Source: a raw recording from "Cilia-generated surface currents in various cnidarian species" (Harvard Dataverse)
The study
A survey of surface water movement, with cilia as the mechanism of interest, in live cnidarians of many groups (corals, anemones, corallimorpharians, zoanthids, octocorals, hydrozoans, jellyfish and others), usually three specimens or colonies per species. No treatments or controls are recorded.

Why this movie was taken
It is one recording of the collection, not chosen for what it shows. The animal is a corallimorpharian, a skeleton-free polyp with knob-tipped tentacles around an oral disc (general knowledge). A concentrated suspension of fluorescent beads (63-75 µm) was applied at an unrecorded time. Single colour view under red fluorescence lighting: beads are bright dots or clumps, and discs when out of focus; no tissue stain is recorded and cilia are not labelled. Orientation is unknown; other objects may be substrate, dish or tools; the round black border is the edge of the optics. 300 frames, 0.1335 s apart, from 3.0 to 42.9 s of a 182 s video (one frame in 4 kept, shrunk 1.50x); about 9.2 µm/pixel (inferred). Beads can also move by sinking, leftover flow or the animal's own movements, and can stick in mucus; whole-view shifts and focus or brightness changes can come from the camera or operator.

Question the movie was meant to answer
Do beads move along the surface of this animal, and if so, where, in which direction and how fast?

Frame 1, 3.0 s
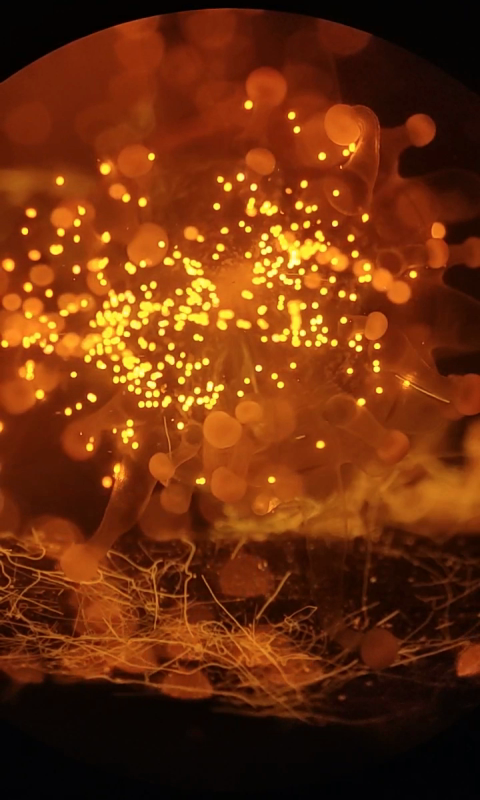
The animal is a Pseudocorynactis polyp, expanded, with translucent tentacles ending in rounded knobs (acrospheres) around an oral disc and central mouth. In corallimorpharians generally, acrospheres are packed with stinging capsules that seize prey, and the tentacles pass food to the mouth. In other hexacorals, ciliated epidermis moves water toward the mouth and then outward toward the tentacles, forming small vortices [PMC13319206]. The beads test whether such transport operates here, but as neither cilia nor mucus is labelled, a moving bead could equally reflect sinking, leftover flow or tentacle movement.

At this moment the polyp is extended rather than contracted: many stalks are stretched out. Beads lie mostly over the oral disc, in dense patches on either side of a paler, bead-poor dome that is probably the mouth cone. Far fewer sit among the outer tentacles, and most acrospheres look clean. Some soft discs, such as a line of them just outside one bead patch, are probably beads out of focus in the water rather than acrospheres. This pattern could come from ciliary or mucus gathering, or simply from where the suspension settled. The tangled filaments below, enlarged in the close-up, are probably algae or fibres on the substrate; few beads have collected there.

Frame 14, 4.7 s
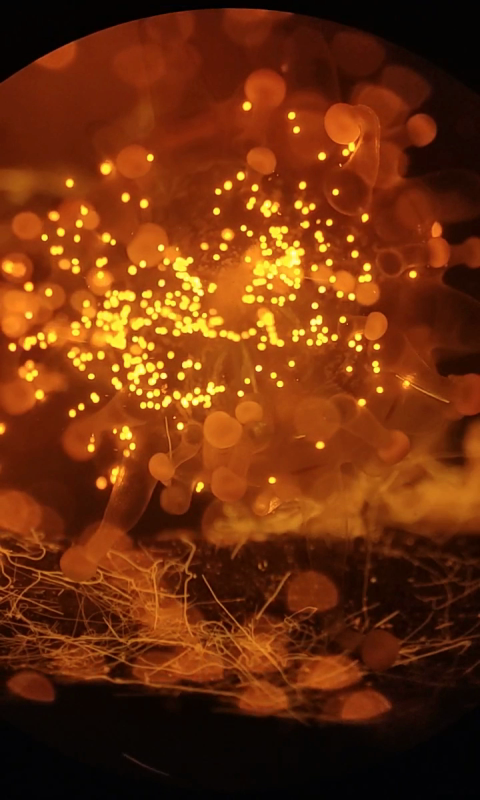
The oral disc already carries beads along converging paths that a single passing current cannot explain. Single sharp beads from the flank and lower disc run toward the rim of the presumed mouth at about 0.2 mm/s. Others start on the opposite side below the mouth, where a short column breaks up and feeds a row, and run toward it at a similar speed. Beads that were already at the rim move back outward over the near flank at about 0.1 mm/s. The polyp is thus moving beads in toward the mouth and out again, as expected of a small vortex beside it. In other hexacorals cilia make vortices near the mouth [PMC13319206], although a local eddy of leftover water would also fit.

The dense sharp clump on the other side of the mouth barely shifts; what slides through it toward the midline, at about 0.2 mm/s, is a file of out-of-focus beads in the water. Beads on the outer flank drift inward at up to about 0.12 mm/s, while many on the lower disc and stalks stay put, probably stuck. Other blurred beads pass over the substrate the opposite way to that file at about 0.4 mm/s.

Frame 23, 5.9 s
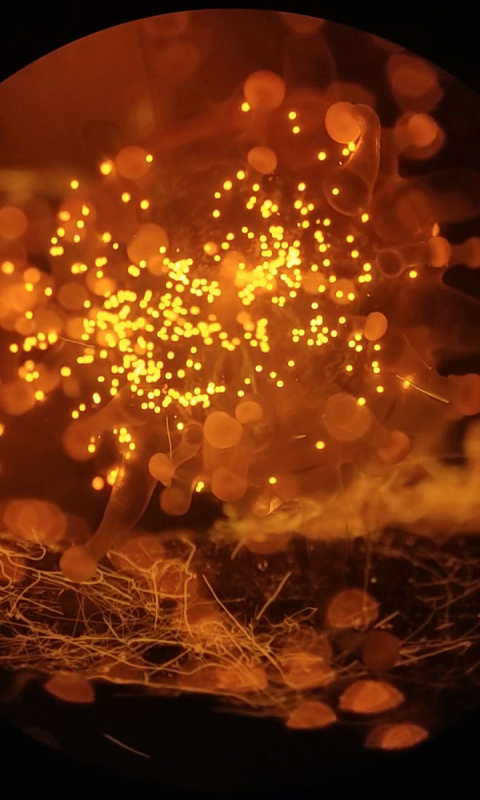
The oral disc keeps drawing beads to the rim of the presumed mouth from two sides. A bead from the near flank reaches it at about 0.27 mm/s, and others from the broken column below the mouth arrive at 0.2-0.27 mm/s. Beads already at the rim turn and creep back outward over the near flank at about 0.07-0.09 mm/s. This in-and-out pattern fits a near-surface vortex driven by cilia better than simple settling, which would not bring beads in and then return them. The tentacles do not bend to push the beads.

The file of out-of-focus beads emerges from behind the sharp clump as a soft glow over the bead-poor dome. It narrows the gap without the clump itself advancing, so this part is carriage in water above the tissue. Outer-flank beads still creep inward but slower, at up to about 0.08 mm/s, as if leftover stirring were fading or mucus were gripping them. Beads on stalks and much of the lower disc stay put. Over the substrate, blurred beads go the other way at about 0.3-0.4 mm/s, so the surrounding water shears and an eddy reaching the disc remains possible. No bead is seen entering the mouth.

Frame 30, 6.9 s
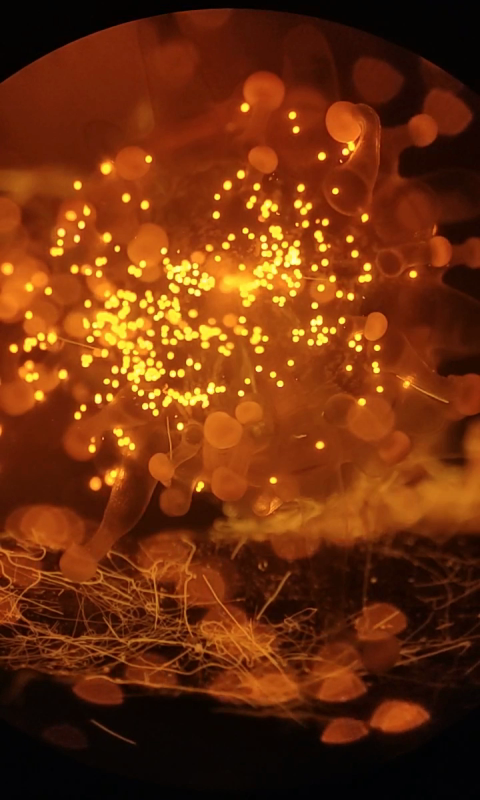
The oral disc's inward delivery eases, while the return path is clearer. Few beads now run toward the presumed mouth, mostly at under 0.15 mm/s, whereas beads along its rim slide outward over the near flank at about 0.06-0.1 mm/s. Beads in the row below the mouth also shift toward that flank at about 0.03 mm/s. Inward and outward paths side by side indicate circulation over the disc rather than one-way gathering, and neither ciliary driving nor a leftover eddy is excluded.

The bead-poor gap appears to close because the glow of out-of-focus beads slides across it at about 0.1 mm/s. These beads overlap the two sharp groups in projection, and nothing shows that they have joined them. The sharp clump they passed has not moved. Outer-flank beads creep inward at up to about 0.06 mm/s, still slowing. Blurred beads over the substrate travel the opposite way to the glow at about 0.25-0.4 mm/s, so the water shears strongly with depth or position. Tentacle stalks scarcely move, so muscle does not carry the beads, and no bead visibly enters the mouth.

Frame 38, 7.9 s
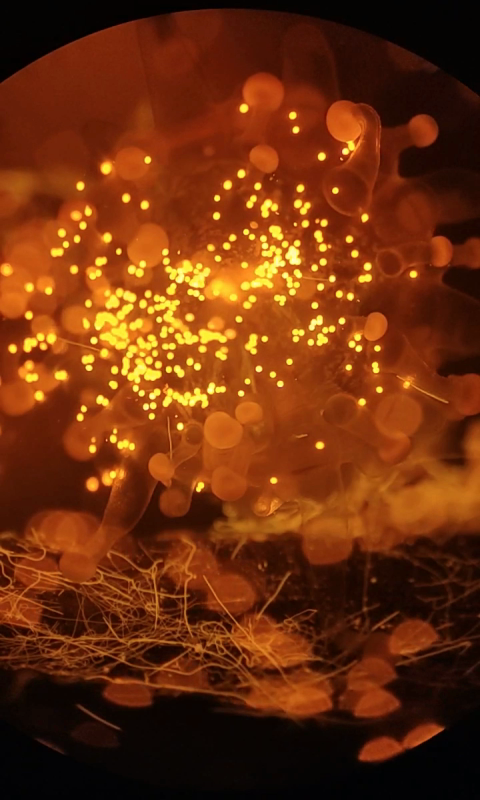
The oral disc again delivers single beads inward. One on the near flank runs about 0.2 mm toward the rim of the presumed mouth at 0.2 mm/s, and another below the mouth climbs toward it at about 0.1 mm/s. At the rim a bead meanwhile slips outward at about 0.09 mm/s, so the circulation seen earlier continues. Neighbouring beads at different speeds suggest that some ride in a moving layer while others are held by mucus or contact.

The soft glow of out-of-focus beads passes over the pale dome at about 0.1 mm/s and reaches the facing group. It lies off the plane of the sharp disc beads, so meeting that group need not be contact, and its drift shows movement of the overlying water more than transport on tissue. It goes the same way as the outward return path, away from the mouth, which argues against swallowing. The polyp is not moving these beads with muscle: its stalks are nearly still, and many beads on them and the lower disc stay fixed. Blurred beads over the substrate still travel opposite to the glow at about 0.25-0.3 mm/s, so circulating water remains a rival to cilia.

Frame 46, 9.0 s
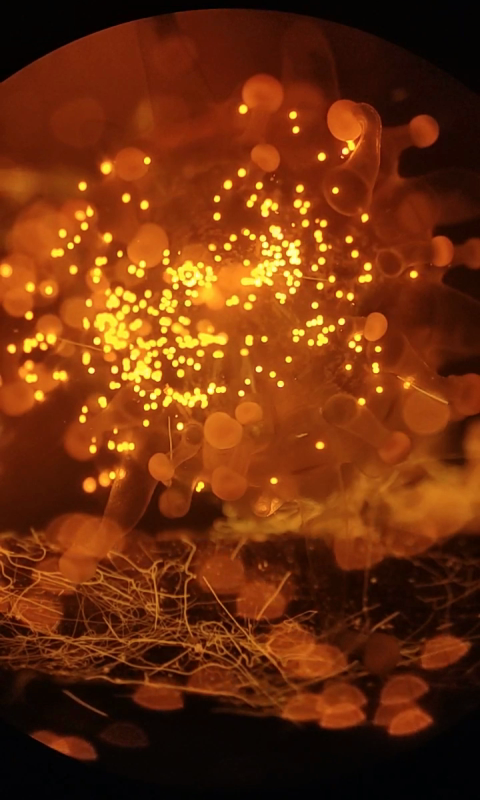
The oral disc delivers a bead from the near flank right to the rim of the presumed mouth at about 0.2 mm/s, and others follow from the same side at 0.1-0.15 mm/s. They gather along the rim with the facing group, which packs into a tighter cluster. The polyp could be concentrating beads where ciliary inflow meets tissue that holds them, and leftover flow alone would less easily stop them at the same edge. No bead passes into the mouth.

The soft glow of out-of-focus beads slides on at about 0.12 mm/s, leaving the pale dome clear beside the sharp clump, which has still not advanced. It continues outward under the lower edge of the facing group instead of vanishing at the mouth, so these beads are passing over, not being swallowed. Outer-flank beads creep inward at up to about 0.04 mm/s.

Free water still shears: blurred beads over the substrate go one way at about 0.25-0.3 mm/s, while a loose fibre below the polyp drifts the opposite way at about 0.17-0.2 mm/s. Water circulation therefore remains a rival explanation for the glow, and less so for sharp beads converging at the rim.

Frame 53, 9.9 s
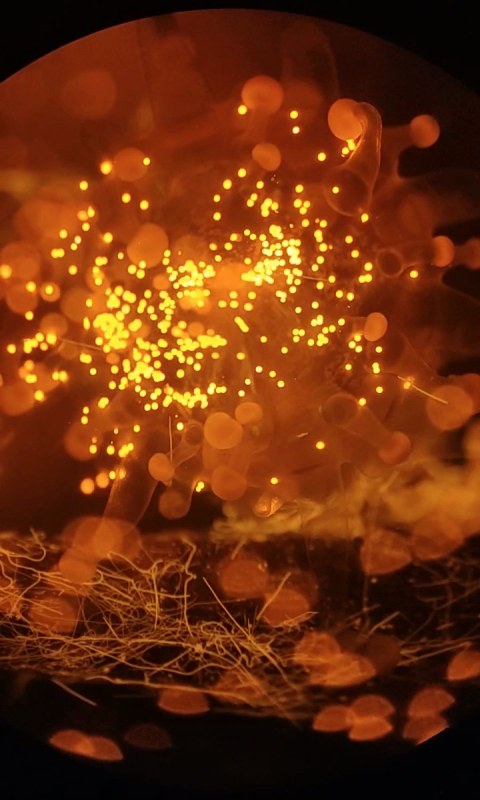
The oral disc keeps feeding beads toward the presumed mouth, so delivery has not paused. On the near flank two beads run inward at about 0.2 mm/s. Below the mouth, a bead pair left over from the broken column turns and heads toward the mouth at about 0.1 mm/s, and on the opposite flank another starts inward at about 0.15 mm/s. Paths converge on one place from both sides, some of them against the drift of the water over the substrate, which favours local driving, probably by cilia. At the same time rim beads slide outward at about 0.06-0.08 mm/s, completing the other arm of a circulation.

The main sharp groups hold station, probably stuck in mucus or resting on tissue, so moving and held beads lie side by side. The out-of-focus glow moves farther outward beneath the facing group at about 0.1 mm/s and remains visible; it has not been swallowed.

Tentacle stalks hardly move. Blurred beads over the substrate continue at about 0.25-0.35 mm/s, while the loose fibre still drifts the other way, so leftover or convective flow persists and may contribute.

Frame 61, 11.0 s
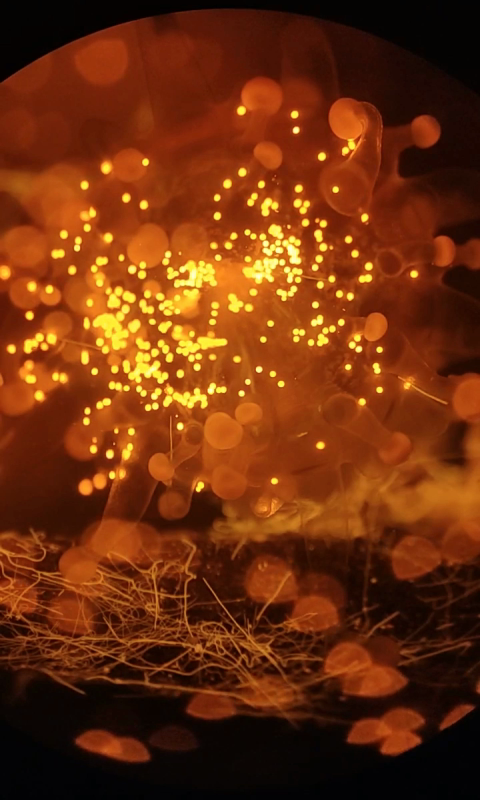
The oral disc delivers beads to the presumed mouth from both sides at once. The bead pair below the mouth glides up to it along a continuous path at about 0.2 mm/s and joins beads there to form a small group. A single bead follows from the opposite side of the lower disc at about 0.23 mm/s, and on the near flank another reaches the rim at about 0.2 mm/s. The opposed beads close on the same spot, and the ones from the far side travel against the sideways drift of the water over the substrate. A single passing current cannot do that; inward ciliary beating around the mouth is the likelier driver, though it is not seen.

Beads stop beside the pale dome and none enters, so the polyp brings particles to the mouth edge without visible ingestion. The soft glow of out-of-focus beads is still distinct below the facing group, outward of the mouth. The sharp clump and most outer beads barely move, and the stalks show no response.

Blurred beads over the substrate travel sideways at about 0.25 mm/s, and the loose fibre slows to about 0.1 mm/s. Most disc beads resist this flow, probably held by mucus or contact.

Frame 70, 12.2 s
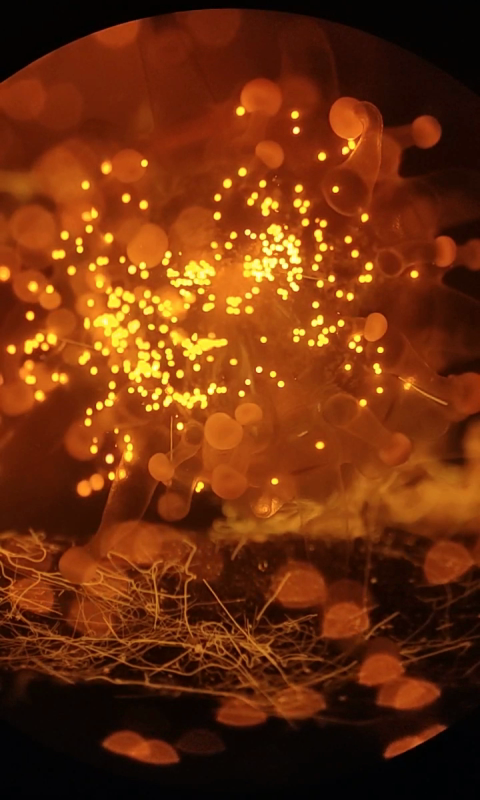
The oral disc's surface transport continues beside beads that do not move. A single bead from the far side runs about 0.3 mm at 0.25 mm/s and joins the small group at the edge of the presumed mouth, while near-flank beads creep the same way, inward, at about 0.07-0.08 mm/s. Both main sharp groups hold station. The polyp therefore has moving paths between stationary patches, as expected if cilia drive a thin layer past beads anchored in mucus or lodged on tissue.

The tentacle stalks stay extended and show no feeding or withdrawal response. One change is in the tissue: on the far flank a small, finely speckled patch begins to show behind a translucent tentacle, probably an acrosphere coming into view.

The surrounding water moves too. Blurred beads over the substrate travel sideways at about 0.2-0.25 mm/s, and those beyond the upper flank drift obliquely at a similar speed. The bead arriving from the far side moved against this sideways drift, so the flow alone does not explain it, although water close to the disc may behave differently.

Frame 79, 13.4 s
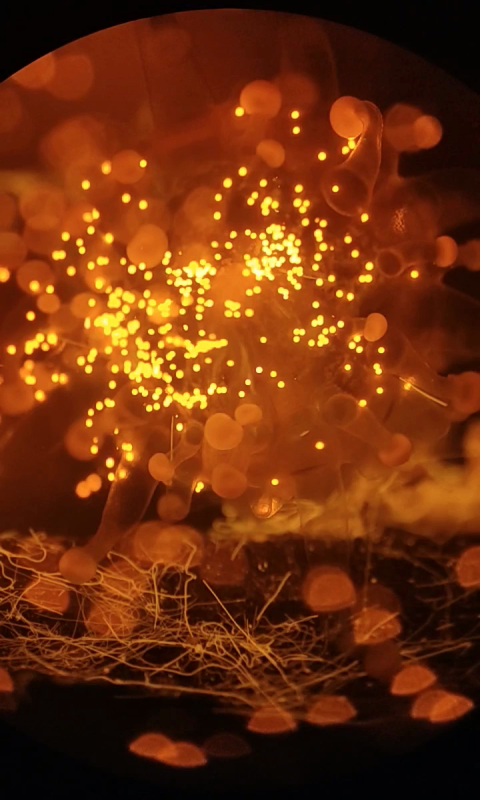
The oral disc sends more beads inward from the near flank: two run about 0.2 mm toward the rim of the presumed mouth at 0.2-0.25 mm/s, and others follow at about 0.08-0.1 mm/s. They start from the lower part of that flank, between clusters that stay in place, so the polyp has a repeatable inward lane rather than a single early episode. Cilia beating along that lane could drive it. The water over the substrate now runs broadly the same sideways way, so this lane by itself cannot separate cilia from flow.

The small group near the mouth, the sharp clump across from it, the beads over the lower disc and those on the stalks keep their arrangement, probably held by mucus or contact. No bead enters the mouth, and no tentacle makes a capture movement. The finely speckled patch on the far flank widens from one side, as if an acrosphere were being uncovered by a neighbouring tentacle.

Blurred beads over the substrate travel sideways at about 0.2-0.25 mm/s, while others beyond the upper flank drift obliquely.

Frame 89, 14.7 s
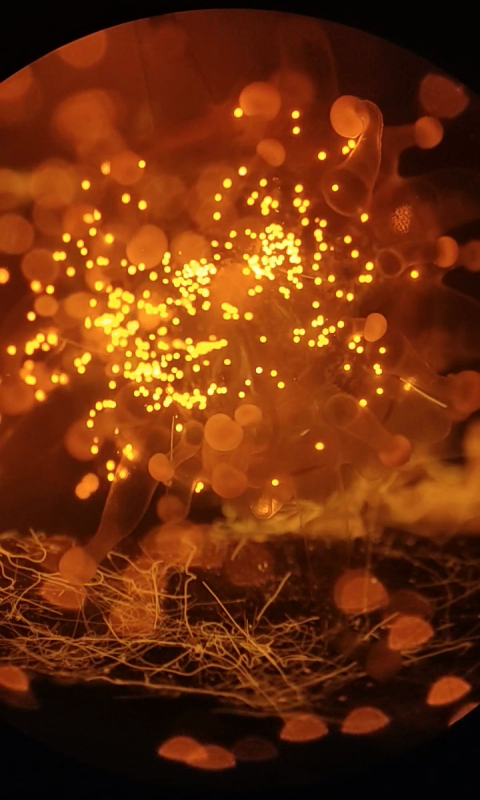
The oral disc keeps its circulation going on the near flank. Two beads run inward about 0.2 mm at 0.16-0.17 mm/s and reach the facing group at the rim of the presumed mouth, while beads just beyond it slide outward at about 0.05 mm/s. The facing group changes shape as arrivals join one edge and others leave along the flank. Inflow faster than return flow is what a small vortex over the surface would give if the inflow lane lies closest to the beating cilia, but depth is not resolved here.

The sharp clump on the other side, and beads on the lower disc and stalks, hold station, so most of the disc still retains what it carries. The pale dome between the groups also stays put. Radiating folds below it support its being the mouth cone rather than a drifting bead. The speckled patch on the far flank is now about half exposed and looks like the textured face of an acrosphere.

Out-of-focus beads over the substrate drift sideways at about 0.2-0.3 mm/s, and beyond the upper flank they drift obliquely off tentacle knobs that scarcely move, so water carries them.

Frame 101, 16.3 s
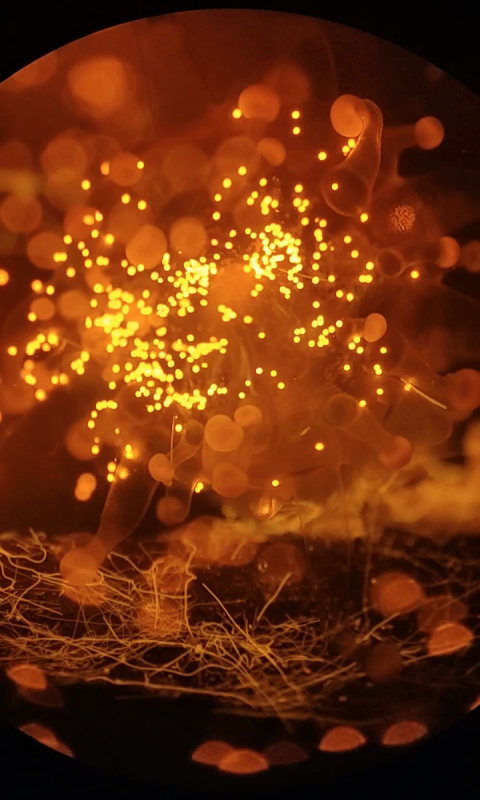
The oral disc continues to cycle beads on the near flank, more slowly. A bead there moves inward at about 0.1 mm/s, and three others drift outward, away from the presumed mouth, at 0.06-0.07 mm/s. The outward ones include beads that had just arrived at the rim, so the polyp brings some particles to the mouth edge and returns them without taking them in. Ciliary vortices in other hexacorals similarly carry water to the mouth and back toward the tentacles [PMC13319206], although leftover or convective flow could also recirculate here.

The sharp clump across the mouth and the beads on the lower disc and stalks keep their arrangement. The small group below the pale dome shifts only about 40 µm. The stalks show no feeding stroke, and the speckled patch on the far flank is now nearly fully exposed.

Out-of-focus beads over the substrate drift sideways at about 0.18-0.2 mm/s, while several beyond the upper flank move together obliquely, the largest at about 0.2-0.25 mm/s. Leftover flow, lamp-driven convection or ciliary pumping by the polyp could all drive them. One dim disc over the substrate stays fixed as beads drift past, so it is probably not a free bead.

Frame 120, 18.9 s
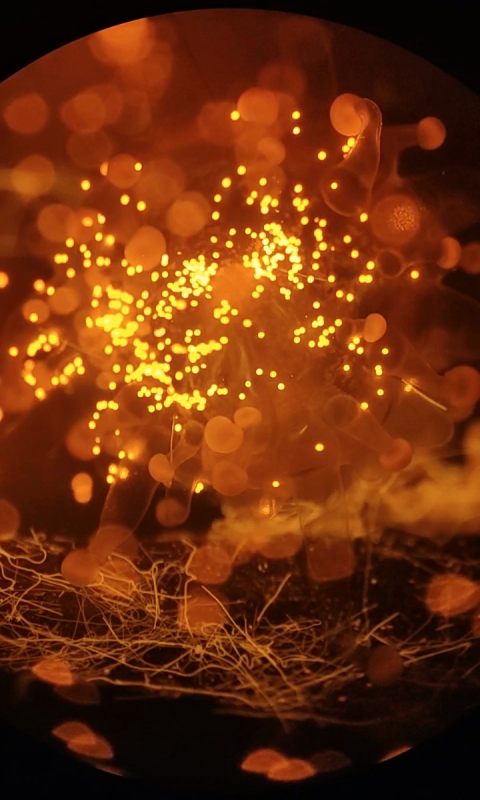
The oral disc's inward lane on the near flank is still active. One bead runs nearly 0.5 mm along it at about 0.2 mm/s, from the lower flank to the rim of the presumed mouth, passing a bead that stays put. On reaching the rim it turns to join the beads that move outward, more slowly, at about 0.03-0.05 mm/s. A fast arm in and a slow arm out, beside each other over roughly half a millimetre, is the pattern of a small vortex. Vortices of similar size are ciliary in other hexacorals [PMC7200650], so cilia are a reasonable driver here, though water currents are not excluded.

The sharp clump, the lower disc and the stalks hold their beads, probably in mucus or by contact, and the small group below the pale dome changes spacing by only about 50 µm. The extended tentacles make no capture movement, although an upper acrosphere has been easing slowly since the start.

Out-of-focus beads over the substrate now drift sideways at about 0.1-0.18 mm/s, slower than at first. Leftover flow is probably fading, yet the inward lane still reaches the speed it had earlier, which favours a driver belonging to the polyp.

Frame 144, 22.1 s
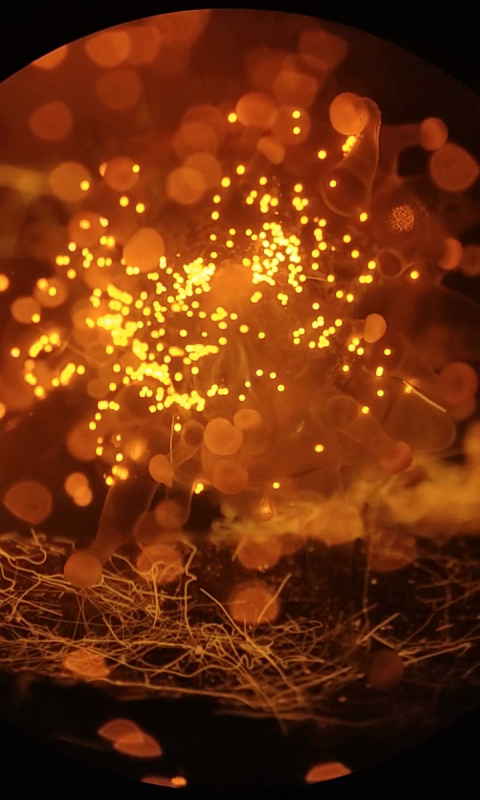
The oral disc still circulates beads on the near flank. Two move inward about 0.3 mm at roughly 0.1 mm/s, one briefly reaching about 0.15 mm/s, while several others travel outward from the presumed mouth at about 0.03-0.04 mm/s. The outward arm also draws a bead off the small group below the pale dome, so that group loosens because some of its beads are carried away, not merely because mucus yields. The polyp thus keeps bringing beads to the mouth edge and returning them, with no ingestion seen.

Both main groups, the row on the lower disc and the beads on the stalks otherwise keep their arrangement, and the tentacles show no capture stroke. The speckled patch on the far flank stays visible as an out-of-focus bead drifts off it. It is probably an acrosphere, its speckles perhaps clustered stinging capsules.

Out-of-focus beads over the substrate continue sideways at about 0.1-0.14 mm/s with little net sinking, and those beyond the upper flank drift obliquely at about 0.15-0.2 mm/s. A circulating flow carries them, sustained by convection, leftover motion or ciliary pumping.

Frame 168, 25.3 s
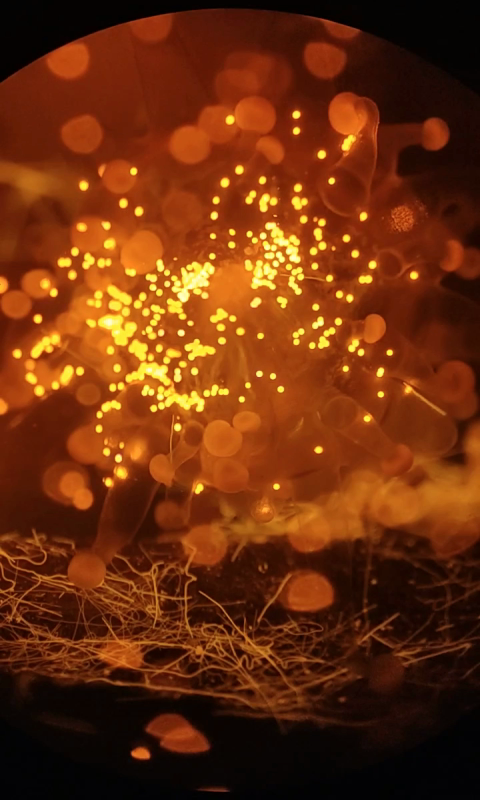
The oral disc's circulation weakens and turns short of the presumed mouth. A bead moving in on the near flank stops some distance before the rim, then swings outward at about 0.055 mm/s, and another leaves the rim at about 0.075 mm/s. The beads around them are mostly held, so the polyp's flow now rearranges a few beads rather than delivering a stream. A fading leftover current or weaker ciliary drag through bead-laden mucus would both give this.

One bead on the far lower-flank stalk creeps about 80 µm along it, away from the disc, at roughly 0.03 mm/s. Outward ciliary transport, sinking or a yielding mucus layer could each carry it, since the animal's orientation is unknown.

The tentacles are not perfectly still. The acrosphere just above the fibres eases about 30 µm sideways while the fibres stay fixed, and upper-flank acrospheres continue a slow shift of similar size that began earlier. Passive bending or slow relaxation is likelier than a feeding stroke.

Out-of-focus beads over the substrate drift at about 0.1-0.14 mm/s, and those beyond the upper flank at about 0.13-0.2 mm/s, so circulation persists without clear further slowing.

